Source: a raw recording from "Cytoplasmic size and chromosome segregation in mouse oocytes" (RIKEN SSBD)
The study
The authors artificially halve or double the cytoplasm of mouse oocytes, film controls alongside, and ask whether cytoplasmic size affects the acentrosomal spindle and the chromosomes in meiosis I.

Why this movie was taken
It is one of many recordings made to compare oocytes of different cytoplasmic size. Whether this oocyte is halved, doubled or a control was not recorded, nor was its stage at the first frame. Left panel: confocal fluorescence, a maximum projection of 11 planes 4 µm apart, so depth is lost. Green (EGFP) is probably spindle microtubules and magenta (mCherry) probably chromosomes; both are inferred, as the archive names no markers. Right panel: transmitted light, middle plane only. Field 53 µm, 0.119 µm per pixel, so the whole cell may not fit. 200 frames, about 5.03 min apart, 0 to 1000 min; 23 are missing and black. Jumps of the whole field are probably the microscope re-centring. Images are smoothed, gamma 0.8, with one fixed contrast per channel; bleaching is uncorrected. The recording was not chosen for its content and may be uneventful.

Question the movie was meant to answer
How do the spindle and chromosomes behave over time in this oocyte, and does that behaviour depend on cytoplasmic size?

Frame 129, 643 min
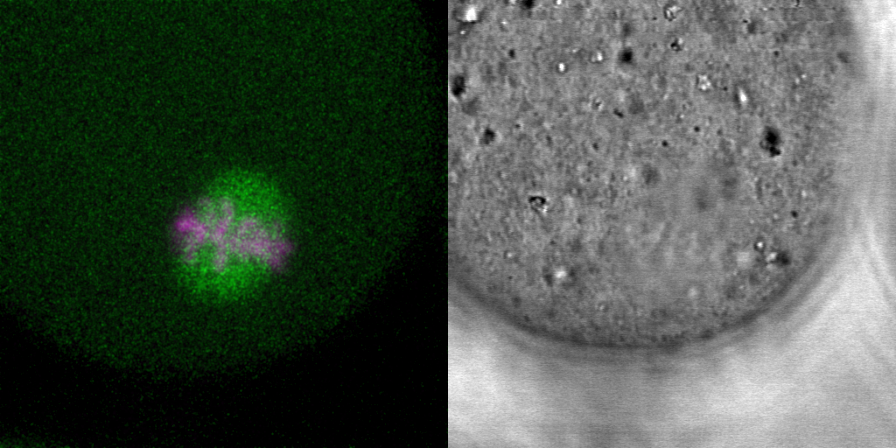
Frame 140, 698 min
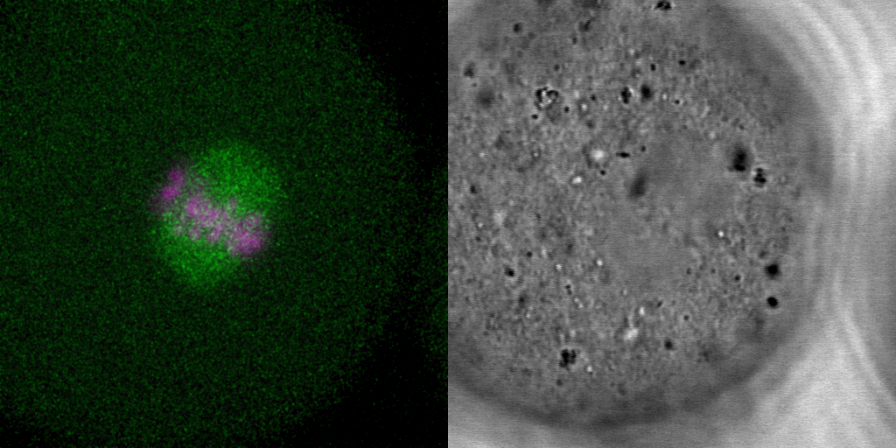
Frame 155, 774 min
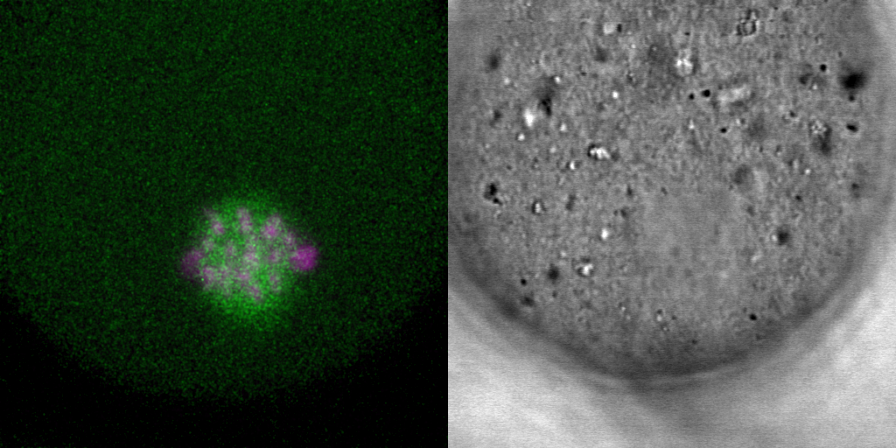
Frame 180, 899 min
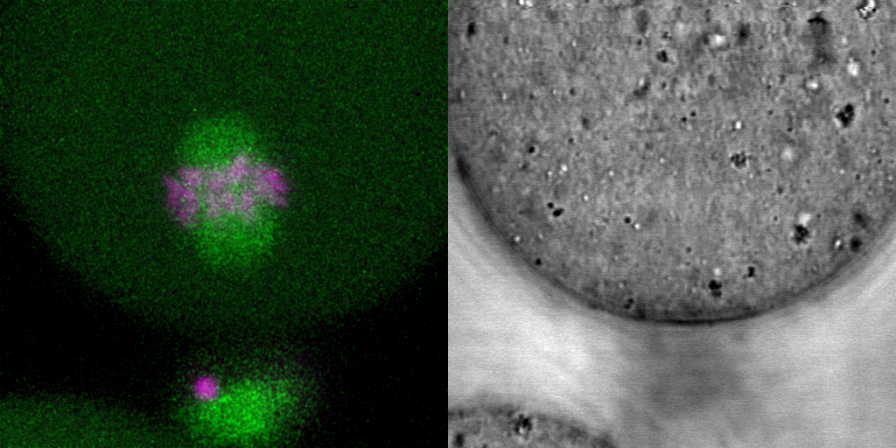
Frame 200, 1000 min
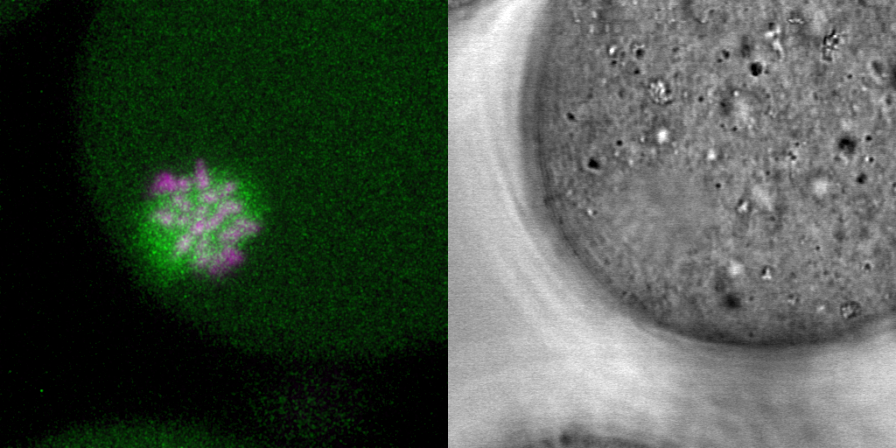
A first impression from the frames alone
The meiosis II spindle stands with one pole toward the visible cortex, and the probable polar body lies on the same axis. Seen: at 643, 769, 884, 899 and 940 min the plate runs roughly parallel to the nearest visible cortex, so one pole points at it across a gap of several µm. Whenever EGFP or mCherry reappears outside the cortex (683, 884, 899, 940 min), it lies almost on the extension of the spindle axis. The in-plane axis wobbles, but this relation returns while organelle patterns change. Established: mouse metaphase II spindles usually lie parallel to the cortex. Inference: a persistent midbody tether, or a cortical domain inherited from meiosis I, could keep the spindle pointing at the first division site. The notes describe turns and gap changes but not this alignment. Main caution: the nearest cortex may lie above or below the spindle, so it could be parallel to a surface not seen here.

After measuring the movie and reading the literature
Second meiotic spindle points its end at cortex
In one mouse egg that had just expelled its first polar body, the next division spindle sat deep inside the cell, mostly with one end toward the nearest visible edge; in one late turn it stayed aimed at that edge while swinging away from the polar body.

A mouse egg normally holds its second meiotic spindle close and parallel to the cortex (PMC8448345). The first reader saw a spindle standing on end, one pole toward the visible cortex, with the polar body on the same line.

What could not be tested comes first. There are no z planes and no actin or midbody label, so distance in depth is estimated and every cause is inference. Neither of two testable oocytes repeats the pattern: nearest-edge angles exceed 60° in 9 of 10 frames of one, and 3 of 3 clean fits in the other give 74-88°. They show only the first hour of meiosis II, so the late window is unmatched.

In this oocyte the static alignment is real. In 54 of 68 frames from 126 to 200 the plate axis is within 30° of the cortex normal, median 15°; the nearest-edge measure gives 55 of 68. The display is a maximum projection and could hide a closer cortex. In 14 of 14 near-equatorial frames the estimated angle is below 45°, assuming an in-plane axis, but 12 of these are late, and other frames are well off the equator. Frames 139-142 go against it.

Does the spindle follow the cortex? For frames 126-184, no evidence: axis and normal do not co-vary, and a fixed direction fits better in 30 of 39 frames. The polar body and the cortex lie in nearly the same direction then, so neither can be favoured. One event separates them. Over frames 185-200 the spindle slides along the cortex from azimuth 93° to 139° and its axis turns from 97° to 142°, while the polar body stays at 90-96°. Axis and normal co-vary (rho 0.83, n=15). The axis ends 80-89° from the body. It was also 45-57° away at 113-116. A lasting tether predicts otherwise, though one broken before frame 193 is not excluded. In the two other oocytes the plate axis did approach the polar body direction, to 3-19°, which favours the first reader's idea somewhat.

The plate is 18-20 µm from the cortex at 115-116 and 10-12 µm at 192-197. A deep spindle approaching pole-first resembles meiosis I, the nearest published case (PMC6168559). I give this 0.40, with chance wobble at 0.25. What would be new is that geometry in metaphase II, in one oocyte. An ascidian paper is nearest to the tether idea (PMC7760350). The archive abstract does not mention orientation in meiosis II; the paper was not available.

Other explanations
1. Midbody tether or inherited division-site domain (first reader). Probability 0.15, including release before frame 193. For: 0-26° to the body in 132-138 and 174-189, and an axis nearly fixed in 126-184 while the body's azimuth was also nearly fixed; plate axes in both other oocytes come to within 3-19° of the polar body direction. Against: 45-57° at 113-116 and 47-89° at 193-200. In frames 126-184 cortex and body lie in nearly the same direction, so those frames cannot separate the two.
2. Projection: the true nearest cortex is above or below. Probability 0.15. For: a check. Against: 14 of 14 near-equatorial estimates below 45°, and the spindle clearing seen in the middle plane.
3. Chance: a slowly wobbling spindle with a roughly constant axis in one oocyte, the late turn being a coincidence. Probability 0.25. For: a check for frames 126-184, one event, no repeats. Against: the joint late turn.
4. Rigid rolling explains the late turn. Probability below 0.05: the polar body and dark cortical patch stayed at the bottom.
5. The outside body belongs to a neighbour. Possible after field jumps and missing frames (a neighbour's division is visible in frames 97-98); it would void the polar-body measurements both ways.

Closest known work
Nearest: PMC6168559 (opened). Same: mouse oocyte spindle migrating pole-first, mostly perpendicular to the cortex at anaphase onset, with perpendicular ones about 24 µm (midzone) from it. Differs: meiosis I. Left as new: the same geometry for hours in one metaphase II oocyte.
PMC8448345 (opened): the mouse metaphase II spindle is held close and parallel to the cortex and turns perpendicular only after activation; here it is deep and perpendicular without anaphase.
PMC7760350 (opened): in ascidians one pole of the second spindle aligns with the first midbody remnant. Nearest to the first reader's tether; differs in species and stage.
PMC10654508 (opened): mouse midbody arms and remnant are present at metaphase II; the passages read do not link them to spindle orientation.
PMC10936925 (not opened; abstract): says the human metaphase II spindle is not always aligned with the first polar body.

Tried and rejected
- Pooled circular-shift control split by time: fails for 126-184, holds for 185-200. The earlier pooled reading was too generous.
- Automatic polar-body detection caught the neighbouring oocyte in several frames after 185; those angles were discarded and body centres set by eye from a check.
- Free transmitted-light circle fits were unstable (34.6 µm at frame 135); a quality-filtered concentric estimate was used, which kept only 18 frames.
- Silhouette fits in the other movies merged oocyte and polar body; L26's radial angles (8-42°) contradict its nearest-edge angles but come from such bad fits (radius 18-24 µm), so nearest-edge was used, except L40 frames 111-113.
- L26's EGFP long axis and plate axis differ by up to 43° in the earliest frames and 8-17° later.
- Meiosis I cell-size estimates were unreliable and are not used.
- Frames 98-110 look roughly along the polar-body line and are not interpreted.

